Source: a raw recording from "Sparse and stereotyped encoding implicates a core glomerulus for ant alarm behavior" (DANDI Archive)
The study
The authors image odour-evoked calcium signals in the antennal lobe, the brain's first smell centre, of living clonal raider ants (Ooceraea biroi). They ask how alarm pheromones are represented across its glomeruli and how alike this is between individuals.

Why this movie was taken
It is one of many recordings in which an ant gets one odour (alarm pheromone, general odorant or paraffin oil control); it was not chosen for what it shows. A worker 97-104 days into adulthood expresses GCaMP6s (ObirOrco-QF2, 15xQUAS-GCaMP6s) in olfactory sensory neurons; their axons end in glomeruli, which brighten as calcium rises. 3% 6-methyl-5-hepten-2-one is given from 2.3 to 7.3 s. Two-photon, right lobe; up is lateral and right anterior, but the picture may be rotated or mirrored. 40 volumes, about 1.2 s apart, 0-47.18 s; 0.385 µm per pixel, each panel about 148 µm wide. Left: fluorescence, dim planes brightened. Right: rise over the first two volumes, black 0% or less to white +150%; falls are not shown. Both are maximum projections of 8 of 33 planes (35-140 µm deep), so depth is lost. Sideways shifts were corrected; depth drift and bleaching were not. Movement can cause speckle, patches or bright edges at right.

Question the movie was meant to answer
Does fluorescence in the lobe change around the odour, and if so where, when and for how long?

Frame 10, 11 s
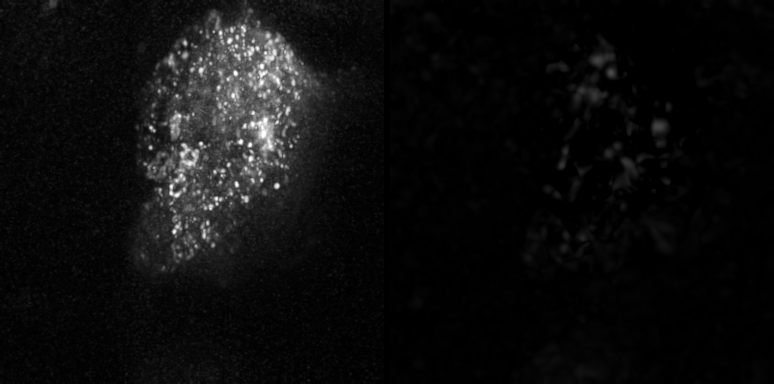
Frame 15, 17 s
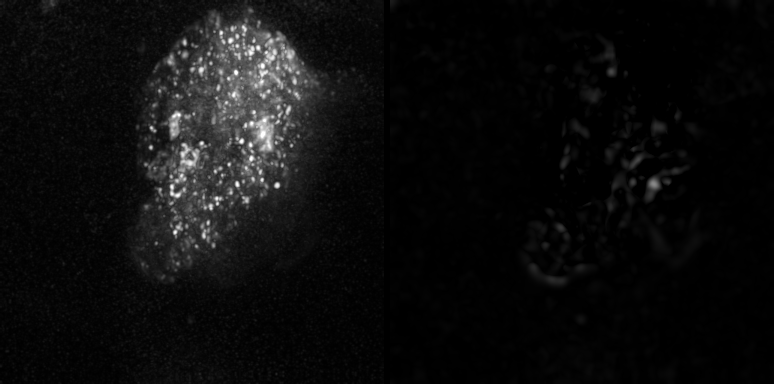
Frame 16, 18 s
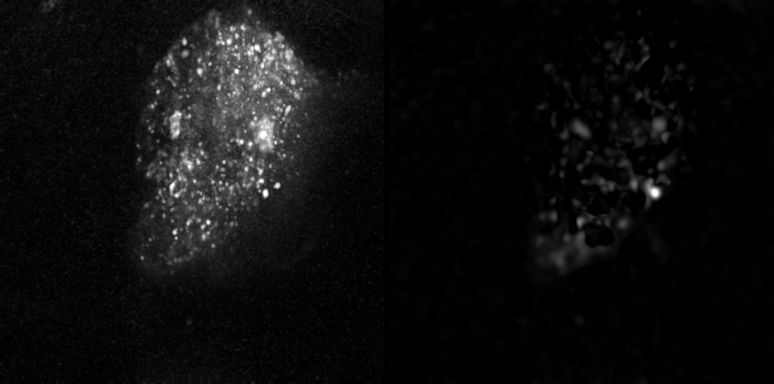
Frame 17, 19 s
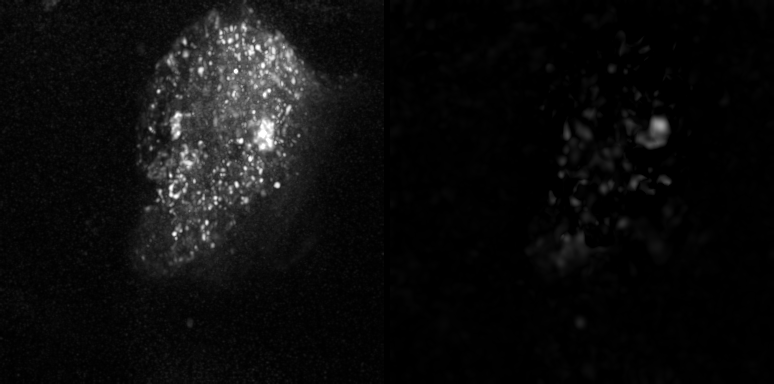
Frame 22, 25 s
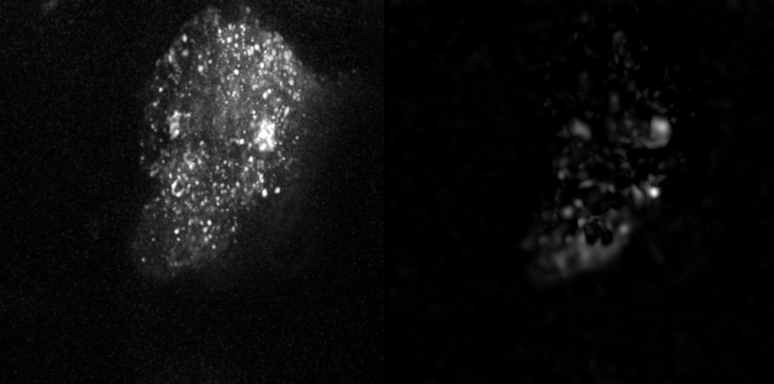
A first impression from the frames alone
One glomerulus-sized group rises seconds after odour offset and holds for many seconds. Frames: a rounded rise first appears about 11 s, weakens, then is strong from about 19 to 25 s. It dims later but reappears as a compact patch at 36, 40 and 44 s. The notes measure it above rest in surrounding-tissue positions matched to volumes before 11 s. Knowledge: GCaMP6s decays within a few seconds at most, so a plateau this long needs continued calcium entry, lingering odour or a slow receptor response. Inference: this is the best odour-response candidate. Growth more than 10 s after offset is late even for slow delivery, so spontaneous firing remains possible.

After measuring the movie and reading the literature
Alarm-odour cluster brightens late and stays bright
One spot in the ant's smell centre brightened for about 10 seconds, beginning well after a puff of alarm odour, and a spot in the matching place also brightened after alarm odours in all four other such recordings opened (three ants in total), so it is probably a slow smell response, although no odour-free control could be checked.

No oil or odour-free trial could be opened and only 8 of 33 planes are in the movie, so that the odour causes this rise is an inference.

A compact cluster of sensory axon endings near the lobe margin brightens after a 5 s puff of alarm ketone. The secure part is a rise from about 18 to 28 s, peaking near 67% dF/F. Comparing volumes in which the rest of the lobe looked alike, its brightness at 19-25 s was 1.42 times its matched value and none of 121 other places was as high. The first rise at about 11 s (9 of 121 as high) and the returns after 36 s (5 of 121) do not clearly exceed ordinary variation. An earlier version of the test was kinder to both. The lobe moves in depth throughout, and maximum projection of planes 15 um apart with a two-volume baseline can produce flicker and distort amplitude; it probably did. It is unlikely to have made the whole 18-28 s rise.

The best evidence is repetition. In 4 of 4 other alarm-odour movies, from three ants in total, the strongest persistent rise of the lobe lies within 2.7-7.8 um of the predicted place, inside a circle covering only 4-5% of the lobe. At the exact predicted place, chosen without looking, 0 of 127, 2 of 141, 0 of 134 and 1 of 161 null places rose as much by 9.7-15.7 s. In the one propionic acid movie that place did not rise, though a patch about 5 um away did. In 3 of 3 other ketone movies the signal stays above half-maximum for more than 20 s; the 4-methyl-3-heptanone response is faster and shorter.

So this is probably a slow response of one stereotyped glomerulus. Homology rests on translating projected images and is untested in 3D. Spontaneous change remains possible: the elongated cluster in this ant drifts slowly in both ketone movies.

The odd feature is timing: half-rise at 18.1 s here and 10.9 s in the repeat, with less than half the amplitude. Weak odour delivery, depth, or neuronal state could each explain one late trial of two.

The nearest opened paper is the same group's PMC11265976, which reports position-matched alarm glomeruli and sums responses over frames 6-40. The source paper itself could not be opened. Prolonged receptor-axon calcium is known in flies. What is left as new is one late, weak trial, which comparison of all this ant's oil and ketone trials in 3D would settle.

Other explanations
1. Spontaneous or drifting activity unrelated to the odour (about 12%). For: the elongated cluster in this ant rises to 1.67 of its matched value by 36-47 s, starts the other ketone movie at about 2.0-2.1 times the lobe and fades to about 1.5; this trial's rise is about 7 s later than its repeat. Trial order was not established. Against: the target place rises after odour in 5 of 5 alarm-odour movies.
2. Depth movement as sole cause (about 4%); as contributor to flicker and amplitude, likely. For: two-volume baseline, 8 planes 15 um apart, texture changes. Against: 0 of 121 null discs as high at 19-25 s, and recurrence.
3. Uneven bleaching (about 1%). Against: the cluster exceeds its own start.
4. Lingering or slowly arriving odour: a version of the best explanation, not excluded; no odour measurement exists here. The related protocol gives a 3 s delay and 5 s of odour.
5. A mechanosensory or arousal response to the air switch (about 1%): absent at the mapped place in 1 of 1 propionic acid movie, but untested with oil.

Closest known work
Nearest: PMC11265976 (opened). Same: group, ant line, imaging, and a few glomeruli matched by position that respond to alarm pheromones; PG_b declines more slowly after 3-hexanone in old ants. Different: the parts read describe no 6-methyl-5-hepten-2-one response and no trial this late. Left as new: only the late, weak trial.
PMC5960692 (opened at passages): Drosophila receptor-neuron axons have prolonged and off calcium responses; most glomeruli return to baseline within the 20 s recording. Differs: fly, other odours.
PMC13733831 (opened, abstract only): spontaneous calcium events in raider-ant sensory neurons, in pupae.
PMC9941220 and PMC2841603 (search openings only): alarm pheromone of this ant; odour imaging in Camponotus.

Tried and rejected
In-plane drift and lobe-wide brightness: rejected. Depth movement alone: rejected for 19-25 s (0 of 121 null discs as high), not for 9.7-15.7 s (9 of 121) or 36-47 s (5 of 121). The same test finds the cluster in the other alarm-odour movies and also flags the elongated cluster. The first run in other movies used places chosen as maxima, which favours a hit; it was repeated at unselected predicted places. The jump at 2.4 s as an odour response: rejected as lobe-wide movement. An edge patch in the propionic acid movie, about 5 um from the predicted place, reached about 47% dF/F, but the predicted place itself shows no depth-matched rise; the between-ant match is coarse (image correlation 0.80-0.84). A flashing spot near x 264, y 192 looks like movement.

